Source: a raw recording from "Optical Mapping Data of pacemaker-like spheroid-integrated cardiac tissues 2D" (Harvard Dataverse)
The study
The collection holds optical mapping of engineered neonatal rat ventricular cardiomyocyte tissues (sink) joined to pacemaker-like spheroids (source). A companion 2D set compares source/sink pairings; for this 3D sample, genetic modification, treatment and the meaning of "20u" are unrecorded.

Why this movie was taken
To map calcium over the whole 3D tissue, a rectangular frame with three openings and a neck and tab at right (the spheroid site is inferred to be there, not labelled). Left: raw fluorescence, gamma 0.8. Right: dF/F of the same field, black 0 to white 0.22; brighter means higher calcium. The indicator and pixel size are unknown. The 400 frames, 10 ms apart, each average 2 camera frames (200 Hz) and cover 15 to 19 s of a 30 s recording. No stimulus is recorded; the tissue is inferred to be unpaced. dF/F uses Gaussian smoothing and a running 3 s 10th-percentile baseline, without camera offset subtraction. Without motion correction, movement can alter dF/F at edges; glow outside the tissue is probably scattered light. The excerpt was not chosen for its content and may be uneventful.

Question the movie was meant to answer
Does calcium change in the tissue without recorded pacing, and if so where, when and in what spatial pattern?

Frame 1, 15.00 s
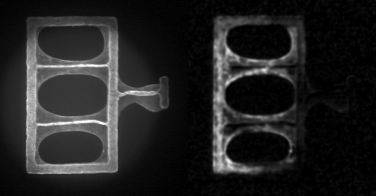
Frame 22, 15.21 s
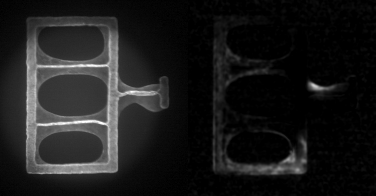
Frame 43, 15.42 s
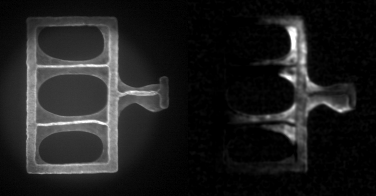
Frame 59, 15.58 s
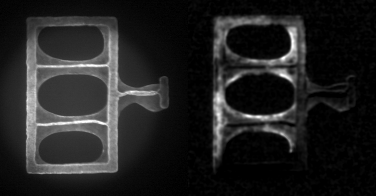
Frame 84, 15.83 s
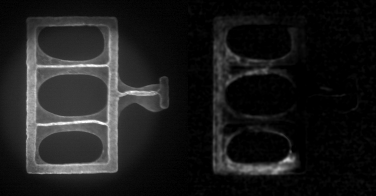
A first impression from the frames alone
In the first cycle the lower corner fires about 0.1 s early, while the wave meant to excite it is on its usual schedule. Seen: at 15.00 s the end-strip wave is near its midpoint and the rest of the frame closely matches 15.68 s, about one cycle later, so the preceding beat was probably on time. Yet the corner is already half risen at about 15.02 s. At 15.11 s it is strong and reaches the rail's end, whereas at 15.79 s only the inner corner has just filled. At 15.21 s calcium is well up the near rail, but at 15.91 s it is still confined to the corner. The notes treat this as the tail leading the neck by 0.16 s instead of 0.06 s. Timed against the strip, it looks like a separate premature activation that joins the tail. It may be excitation leaking past the spot where the opening's border signal normally stops, or local ectopic firing. It is also a natural perturbation: the next neck interval stays near 0.69 s, which argues against the corner timing the neck.

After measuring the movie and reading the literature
One corner fires early; the main rhythm continues
In one of 24 recorded beats, a corner of a lab-grown heart tissue fired about a tenth of a second too soon, next to tissue that had not yet returned to rest, while the beat at the presumed pacemaker side kept its usual schedule.

What cannot be tested comes first: this file begins at 15.00 s, in the middle of the event, so its cause is not visible.

Each beat appears first in the neck, crosses the frame, returns along the lower end strip and reaches the near lower corner about 0.59 s later. A tail then climbs the near rail as the next neck beat begins. In one of 24 beats, the first of this movie, the corner breaks the sequence (0 of 18 in the other three recordings of the same tissue). It reaches half-rise at 15.012 s, 94 ms early. Outer corner and rail follow 89 and 93 ms early, the strip is about 20 ms early and the neck is on schedule. Raw fluorescence shows it too. Baseline processing or two-frame averaging cannot create a 94 ms raw shift. The widefield image does sum depth, so partly activated layers could be hidden, and cutting at 15.00 s hides the onset.

The premise that the preceding beat was on time holds for the neck, bridge and border, but not beside the corner. At 15.00 s the right half of the strip carries 32-41% of a transient. Its level just before the upstroke is 0.35-0.36 in this beat and at most 0.02 in the other 23. Matched to normal decay, this residue implies a last activation near 14.61-14.70 s, ordered right to left. I infer a local disturbance already under way. Counter-evidence is real: the residue does not decay over four frames although control regions do, estimates shift 20-50 ms with the frame used, outer-corner residue is weak, and later peaks fall only 0-7% in raw. A prolonged transient plus a focal beat is therefore a serious rival. A leak past the border spot fits in timing, but tissue below the spot rises after the corner. Reentry and focal firing are not separated.

The natural-perturbation argument is supported by one event: after the corner's 94 ms advance, the next neck intervals were 0.695 and 0.693 s. Across recordings the neck-to-corner delay stays at 0.587-0.600 s while corner-to-neck shrinks from about 100 to 60 ms as the period shortens. This fits a corner that follows the neck. It is correlational, and the neck as spheroid site is itself inferred.

The record describes no beats and no source paper was found. Ectopic and reentrant activity beside pacemaker spheroids in neonatal rat cultures is known (PMC6864514). What is left is one instance in a 3D frame, which the full 30 s recording could explain.

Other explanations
- Focal ectopic or triggered corner beat, with the strip residue a prolonged or partial transient of the normal preceding wave: about 30%. For: the corner precedes its usual input, and the residue is flat. Against: no such residue precedes any of the other 23 strip beats.
- Leak past the border 'spot': about 15%. For: the spot fires at about 14.83 s by extrapolation, so a slow crossing could reach the corner near 14.99 s; the gap is raised in frame 1. Against: tissue just under the spot rises later (15.037 vs 15.012 s; x104, y152-154 at 3-5 frames vs 0-2 for most corner pixels), and it does not explain the strip residue. One pixel beside the spot was already above threshold at frame 1, so a narrow or deep path is not excluded.
- Ordinary strip wave merely early: under 5%; the strip is about 20 ms early, the corner 94 ms.
- Motion, baseline or decoding artefact: under 5%; present in raw, and recordings 2-4, processed alike, have normal first beats.

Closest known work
- PMC6864514 (opened by passages), nearest: calcium mapping of pacemaker spheroids with neonatal rat myocytes. Same: source versus sink, ectopic and reentrant sink activity. Differs: 2D monolayers. Left as new: only this instance, one local early activation in a 3D frame with the neck beat on schedule.
- PMC4452796 (opened by passages): spontaneous ectopic and reentrant calcium activity in neonatal rat monolayers; no spheroid, no 3D frame.
- PMC10604593 (opened by passages): review of reentry and unidirectional block in engineered tissue; framework only.
- PMC7070090 and PMC7031392 (not opened; listed): circulating waves in hiPSC tissue rings.

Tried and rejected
- Running-baseline reconstruction, to ask whether the disturbance lasted several beats: inconclusive. Strip and outer corner start high (0.10-0.12 to 0.04-0.05), but normal strip60 drifts too (0.097 to 0.061).
- Direction inside the corner in cycle 1: unresolved; most pixels from x92 to x102 at y158-162 cross within about 2 frames.
- Self-consistency of decay estimates: passes for rails, border and bridge, fails in the strip, where residue is flat.
- A wave from the neck down the rail causing the residue: disfavoured, since implied outer-corner time (14.54 s) precedes the rail (14.60-14.66 s); this rests on the same inference.

